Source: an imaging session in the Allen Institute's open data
# Early cells, late cells and a pause: how a resting mouse's visual cortex divides up half a second

In this mouse, visual cortex was no more active in front of high-contrast moving stripes than after a second of grey screen. The stripes changed which neurons were active, and when. A small group, concentrated at one depth, answered within about a tenth of a second when stripes appeared or changed their tilt. A larger group, commonest a little deeper, built up slowly. When the stripes vanished, most of the population paused, and a third group rebounded into the gap.

That rebound matters because the experiment was designed to find prediction errors, the signals that neurons might emit when an expected event fails to occur. The rebound looks like such a signal, but it was about as large when the gap was entirely predictable. What did change it was a slow walk, which reweighted all three groups.

## The system and the experiment

Primary visual cortex (V1) receives the eye's signals through the thalamus and passes them to higher areas, including its neighbour, the lateromedial area (LM). Here 1,800 neurons, 1,027 in V1 and 773 in LM, were imaged together for 74 minutes in a four-month-old female. Each area was sampled at nominal depths of about 60, 200, 325 and 400 µm, nearly 11 times a second. The neurons carried a fast calcium indicator, jGCaMP8s, targeted to the cell body and expressed in excitatory and inhibitory cells alike. Activity is given as the percentage change in fluorescence (ΔF/F).

The mouse had no task. She stood head-fixed on a disc and moved faster than 2 cm/s for 11% of the time. For 28 minutes she saw a sequence of drifting gratings (90°, 45°, 0°, 45°, then grey), each element lasting 267 ms, 1,248 times over. The third element was occasionally swapped for one of four surprises, 35 times each. Before and after came identical blocks of spaced gratings, in 14 directions, each shown for 367 ms with 333 ms of grey between. Later blocks included a gapless random stream of gratings and one grating at uneven intervals. The session is labelled as the first of its series, so expectations probably had only minutes to form.

The standard properties were present: 77% of neurons distinguished among the directions, 64% responded repeatably to a textured movie, and 39% had a detectable receptive field. The V1 and LM patches viewed different parts of the screen, which may contribute to their differences. All measurements below come from this one session. Ranges in brackets are 95% confidence intervals.

## 1. Three groups take turns, and depth sets the mix

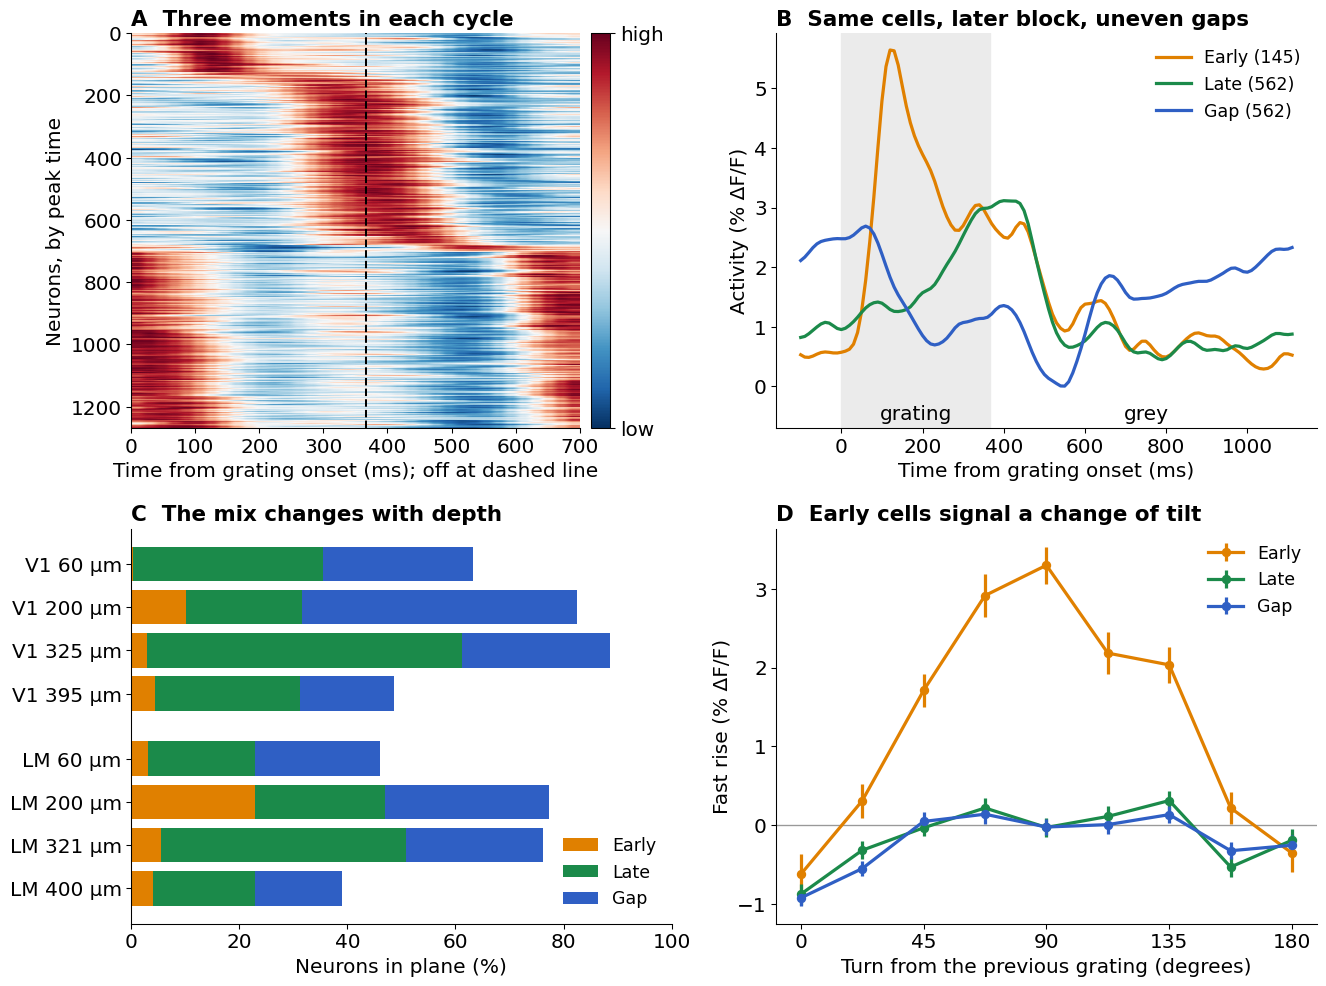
Some 70% of neurons followed the rhythm of the spaced gratings, and their peaks gathered around three moments (panel A). **Early cells**, 8% of all neurons, peaked about 120 ms after a grating appeared. **Late cells**, 31%, climbed for as long as it lasted and peaked near 380 ms. **Gap cells**, another 31%, were held down by gratings and peaked about 300 ms after one disappeared.

These were fairly stable traits. Of the rhythmic cells, 76% kept their group between blocks 34 minutes apart, where chance would give 41%. The groups kept their timing in a separate block with uneven intervals (panel B). They need not be genetic cell types, and early cells shade into gap cells: a border drawn 30 ms sooner would make about 12% of neurons early.

The groups were intermingled within a plane but unevenly spread across depth (panel C). Of the 145 early cells, 111 lay at 200 µm, where they made up 23% of LM neurons and 10% of V1 neurons. The top plane of V1 held one early cell among 237, although its recordings were among the least noisy. Late cells dominated near 325 µm, at 58% of V1 neurons and 45% of LM neurons. Gap cells were half of the V1 population at 200 µm. The deepest planes were dim, so their shares are probably underestimates.

At 200 µm, early cells reached half their peak about 60 ms after onset in V1 and 85 ms in LM, the order expected if V1 drives LM. Cell bodies were also smallest at this depth, about 13 µm across in V1 against nearly 16 µm at 325 µm. The 60 µm planes were already rich in cell bodies, so the nominal depths may be underestimates. My guess is that the 200 µm planes lie near layer 4, the main input layer, and the 325 µm planes near layer 5. Early cells would then reflect incoming drive, and late cells the slower build-up of local recurrent excitation.

## 2. Early cells report a change of tilt

In the random stream, the early burst depended on the preceding grating (panel D above). A 90° turn raised early cells' fluorescence by 3.3% within about a tenth of a second. A 45° turn gave 1.7%, and a 22.5° turn only 0.3%. A complete reversal of motion, which leaves the tilt unchanged, gave no rise. As groups, late and gap cells showed almost no fast rise for any turn.

Early cells were still selective. A grating near a cell's preferred tilt raised its signal by 5.5% after a very different grating, but by only 0.5% after a similar one. Nor was this simply because the cells were already active: the group reached 5.3% after a right-angle turn and 2.0% after an unchanged tilt. The effect was detectable individually in 23% of early cells, against 3–4% of the others.

The likely mechanism is rapid adaptation of inputs that are tuned to tilt but indifferent to direction. A quarter of a second of one grating would weaken those inputs, leaving only differently tuned ones able to produce a burst. Such a circuit detects change with a memory of one stimulus, and needs no knowledge of the sequence.

## 3. Removing a grating causes a pause and then a rebound

When the sequence reached its grey element, activity fell significantly in 61% of neurons and rose in 3%. Gap cells reached their low point after 170–200 ms and then shot up to a peak at 290–320 ms. The pause belonged to the cells themselves, since 46% still showed it after the glow of the surrounding tissue was fully subtracted.

In the regular blocks the rebound arrives just as the next grating is due, so it could pass for anticipation. However, it came at about the same delay after unpredictable blanks in the random stream. It also came when intervals were uneven and no grating arrived, though at about half the size. The end of the stimulus sets its timing.

The rebound carried little information about what had vanished: its size depended on the preceding direction in only a few per cent of gap cells. It waxed and waned in V1 and LM together, with a correlation of 0.46 across trials, against about 0.2 at other moments and 0.07 when one area was paired with the other's next trial.

If the grey continued, gap cells stayed active. Late in a one-second gap they averaged 4.0%, against 1.7% during gratings. This offset the loss of grating-driven activity, so the whole population averaged 2.1% on grey and 2.0% on gratings. Prolonged grey was not tested.

Other work has found that visual stimuli can set off waves near 5 Hz in the visual cortex of awake mice (Communications Biology, 2026, PMC12894671). The pause and rebound may be a single cycle of a similar, slower rhythm, perhaps arising as thalamic or cortical cells escape from inhibition. Calcium signals cannot establish that.

## 4. Surprising blanks, repeats and turns drew mostly ordinary responses

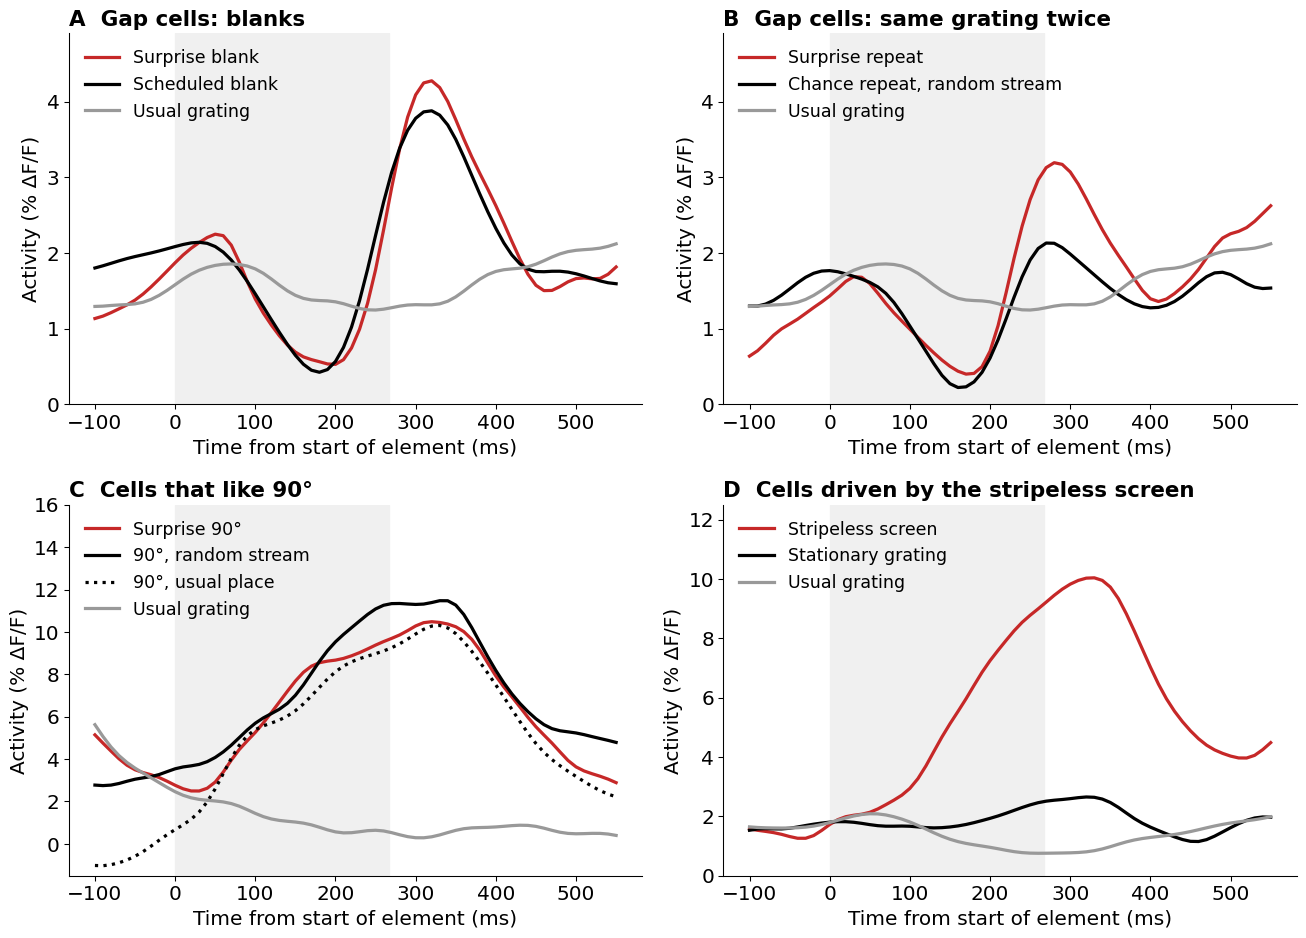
When grey replaced the expected third grating, 122 neurons (7%) became more active than usual. They could be taken for omission detectors. But the sequence contains its own control, because the scheduled blank lasts equally long and follows the same 45° grating. Of those 122 cells, 88% also rose after the scheduled blank. Across gap cells, the rebound to the surprise was 1.03 times the scheduled one (0.81–1.26; panel A). At most about 1% of neurons were significantly more active after the surprise blank than after the scheduled one, and about as many were less active.

A second surprise showed the 45° grating again in place of 0°. Unexpectedly, this also produced a pause and rebound, although the screen never went blank (panel B). Chance repeats in the random stream did the same, whereas turns of 45–135° produced no rebound. Each grating is listed as starting from the same position, so a repeat should make the stripes jump by about half a cycle. That might abruptly withdraw drive from the active cells without recruiting a differently tuned set. The trigger for the pause may therefore be any sudden loss of drive that nothing replaces.

One result leans towards a surprise signal: the rebound was 1.5 times larger for surprise repeats than for chance repeats (1.1–2.2). However, even scheduled blanks gave 1.3 times the rebound of blanks in the random stream, so much of this may be a difference between blocks.

The third surprise was a 90° grating out of place. The 121 cells that favoured this grating responded 0.95 times as strongly as they did in the random stream (0.82–1.09; panel C). In V1 the response was about a fifth larger than at the grating's usual place, but there it follows grey instead of another grating.

Predictable gratings were weakened unevenly. The 0° grating evoked 0.95 times its random-stream response, and the 90° grating 0.84 times. The 45° grating, shown twice per cycle, evoked only 0.61 times (0.58–0.65). One recent showing in the random stream caused no such loss. Adaptation building over many repeats is the simplest explanation, though suppression of the expected cannot be excluded.

Tuning, adaptation and rebound could thus account for most of these responses, although a surprise bonus of 10–25% could have been missed. Other experiments have found enhanced responses to unexpected orientations (Nature Communications, 2023, PMC9981605). Another found extra activity after four days of training when one grating was held on in place of the next, but none for substitutions (2024 preprint, PMC10849505). This session may show the circuit before such learning.

## 5. The strongest surprise was a different kind of picture

The fourth surprise, nominally a halt of the motion, excited 20% of neurons, more than any other. Yet the stimulus record gives it full contrast and no stripes, which implies a change in brightness across the whole screen. The halts in the control blocks were true stationary gratings.

The cortex treated the two as unrelated. Cells driven by the stripeless screen rose by 7.1% for it and by 0.6% for a stationary grating (panel D above). Stationary gratings excited their own set, 16% of neurons, and the two patterns across the population were nearly uncorrelated. About half of the cells driven by the stripeless screen were gap cells.

The simplest reading is that these neurons prefer broad changes in brightness, and that stripes suppress many of them. Because this picture never appeared as an expected event, a contribution from novelty cannot be excluded.

## 6. Walking favours late cells and fills in the pause

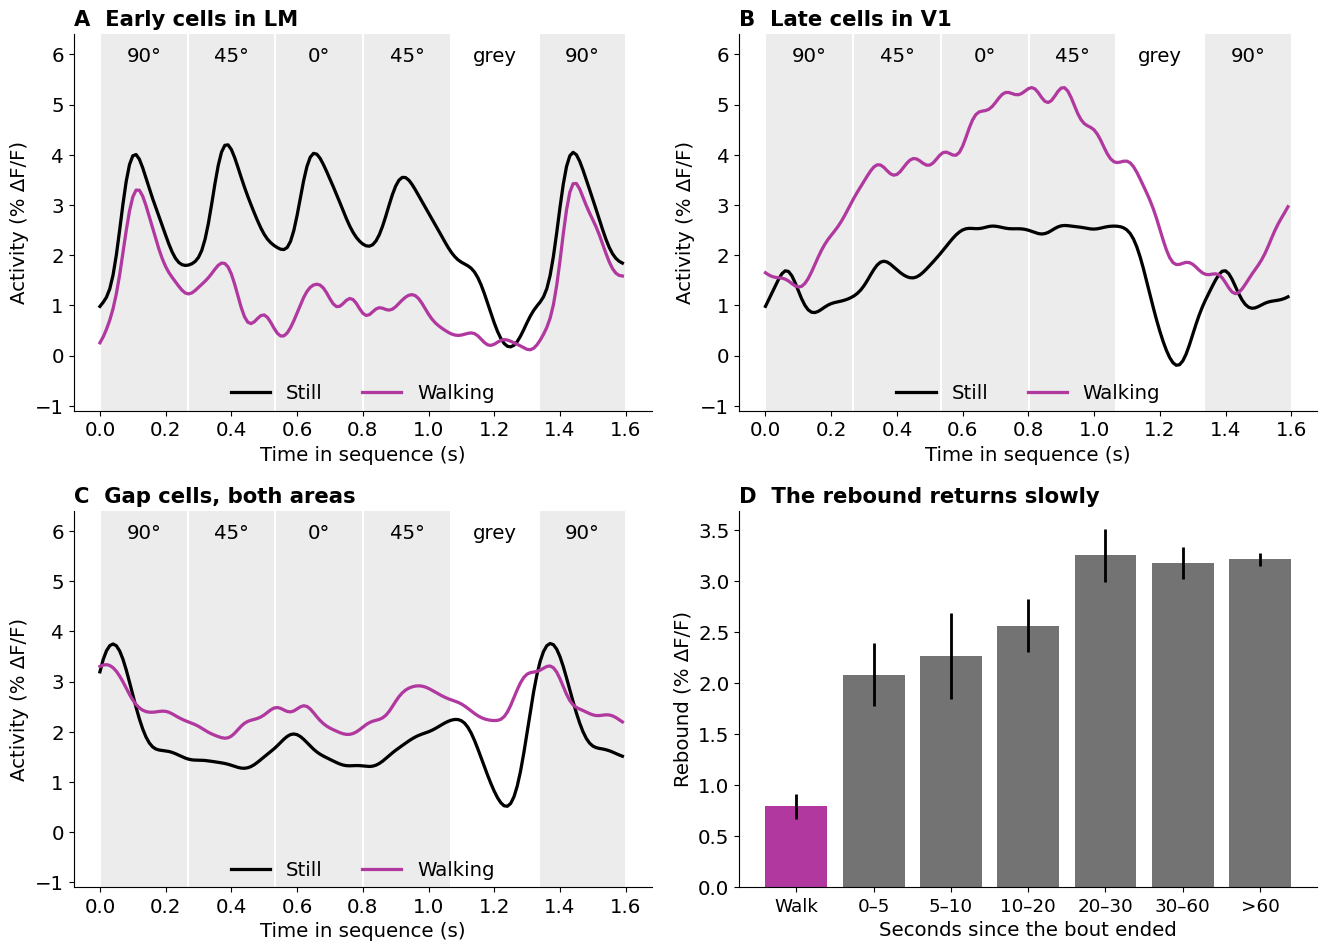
The mouse walked at only 4–5 cm/s, yet the three groups responded in different ways. Across about 90 sequences during walking, late cells were 69% more active than at rest and early cells were 42% less active. The gap cells' rebound shrank by about three quarters, mostly because the pause before it filled in (panel C).

The areas leaned in different directions. In LM, early cells lost 61%: their bursts at each turn collapsed, while the burst after grey survived (panel A). V1's early cells showed no consistent change, with about as many rising as falling. Late cells gained 96% in V1 (panel B) and 29% in LM. Individual neurons varied, with about half of late cells significantly enhanced and a quarter suppressed.

The three overall effects had the same sign in each of the five main walking bouts and survived subtraction of the surrounding tissue's signal. They recurred in other stimulus blocks, though early cells lost less there. Movement of the brain could shift overall levels, but is an unlikely cause of changes tied to particular moments in the sequence.

The change also outlasted the movement. In the first five seconds after a bout's last step, the rebound averaged about two thirds of its resting size, and it needed roughly 20 seconds to recover, though bouts varied widely (panel D). This suggests a slowly fading state of arousal, plausibly set by acetylcholine or noradrenaline, though neither was measured.

Electrical recordings have shown that locomotion shifts V1 responses from transient to sustained and damps their oscillations (Horrocks, Rodrigues and Saleem, Nature Communications, 2024). This session broadly agrees. It adds that part of the shift is a reweighting of different neurons, with late cells gaining most in V1 and early cells losing in LM.

## 7. Responses faded in the first minute, then grew, most clearly in V1

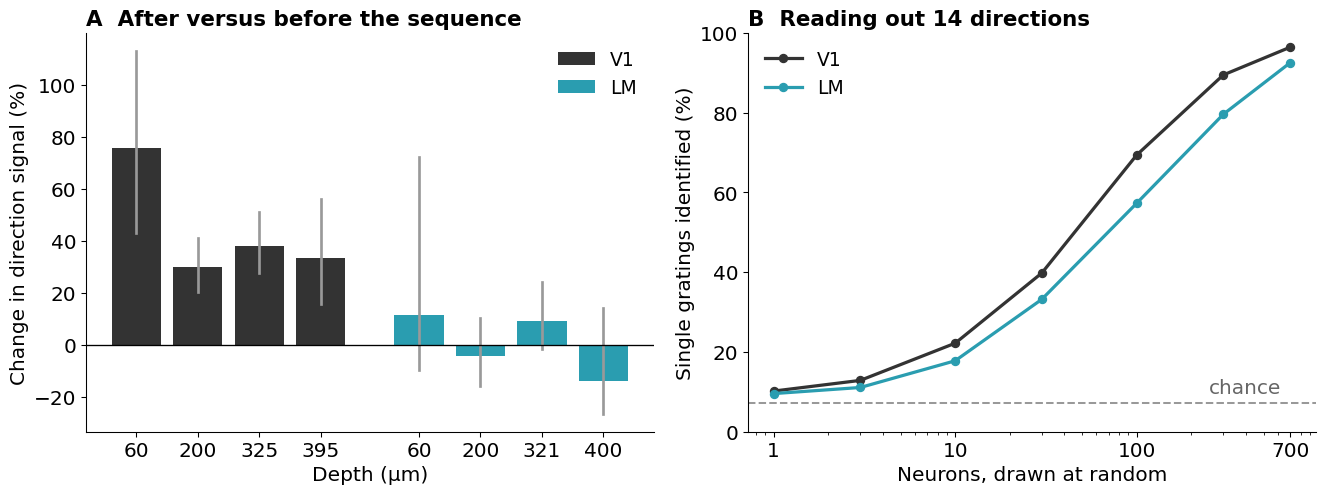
The clearest fading came at the very start. Within a minute of the first grating, direction-specific responses fell by about a third in V1 and a fifth in LM. The rebound did the opposite: it was absent over the first ten or so gratings and nearly full-sized within about a minute. Both changes fit a mouse settling from initial alertness, though adaptation, or learning the rhythm, could contribute.

The long sequence then produced no progressive fatigue. With the mouse at rest, tuned responses in its last third were 15% larger than in its first third in V1, and 5% larger in LM. When the spaced gratings returned, V1's direction signal, meaning how much each cell's response differs among directions, was 36% larger than before (29–42%), leaving aside the first minute of each block. It grew at all four depths (panel A). LM showed no net change on this measure, rising for some directions and falling for others.

Days of exposure to one grating selectively enhance V1's evoked potentials for that grating, while weakening the calcium responses of layer 4 cell bodies (Frontiers in Cellular Neuroscience, 2020, PMC6971207). The change here was general. Responses rose for all 14 directions in V1, by 40% for the three in the sequence and 29% for the rest, and the two ranges overlapped.

A slow change in state or overall gain is therefore more likely than learning of the sequence, though a shift of gaze or eyelid remains possible. The contrast between areas may be partly optical. The focal plane drifted by 6–11 µm over the session, and cells that brightened gained far more signal than cells that dimmed. LM's cells dimmed more, and among cells of steady brightness the signal grew by roughly 40% in both areas.

## 8. A few cells carry the first news, and hundreds give precision

The direction of a single grating could be read from 10 random V1 neurons on 22% of held-out trials, where chance is 7%. One hundred neurons gave 69% and 700 gave 96%. The same numbers of LM neurons gave 18%, 57% and about 92% (panel B above). All 1,800 together reached 99%.

Which cells mattered depended on the moment. Between about 50 and 140 ms after onset, the 145 early cells alone identified the direction on 51% of trials, as well as the entire population did. An equal number of late cells managed 25%. By 280–370 ms the late cells had caught up, at 77% against 79%.

Behaviour was about as legible as the stimulus. Thirty random cells told walking from rest with 85% accuracy, and told apart two gratings at right angles with 87%, where chance is 50%. Walking significantly raised or lowered 58% of neurons, probably because arousal reaches much of the network at once. Any one direction drove only about a tenth of them.

## What this suggests

In this resting mouse, V1 and LM marked the boundaries of visual events, with an early burst when the tilt changed and a pause and rebound when drive was withdrawn. During walking, the pause filled in, LM's bursts weakened and sustained responses strengthened. Whether this serves to detect events at rest and track them in motion is a guess. The firmer lesson is that a cortex can answer omissions and repeats vigorously while showing little sign of having expected anything else.

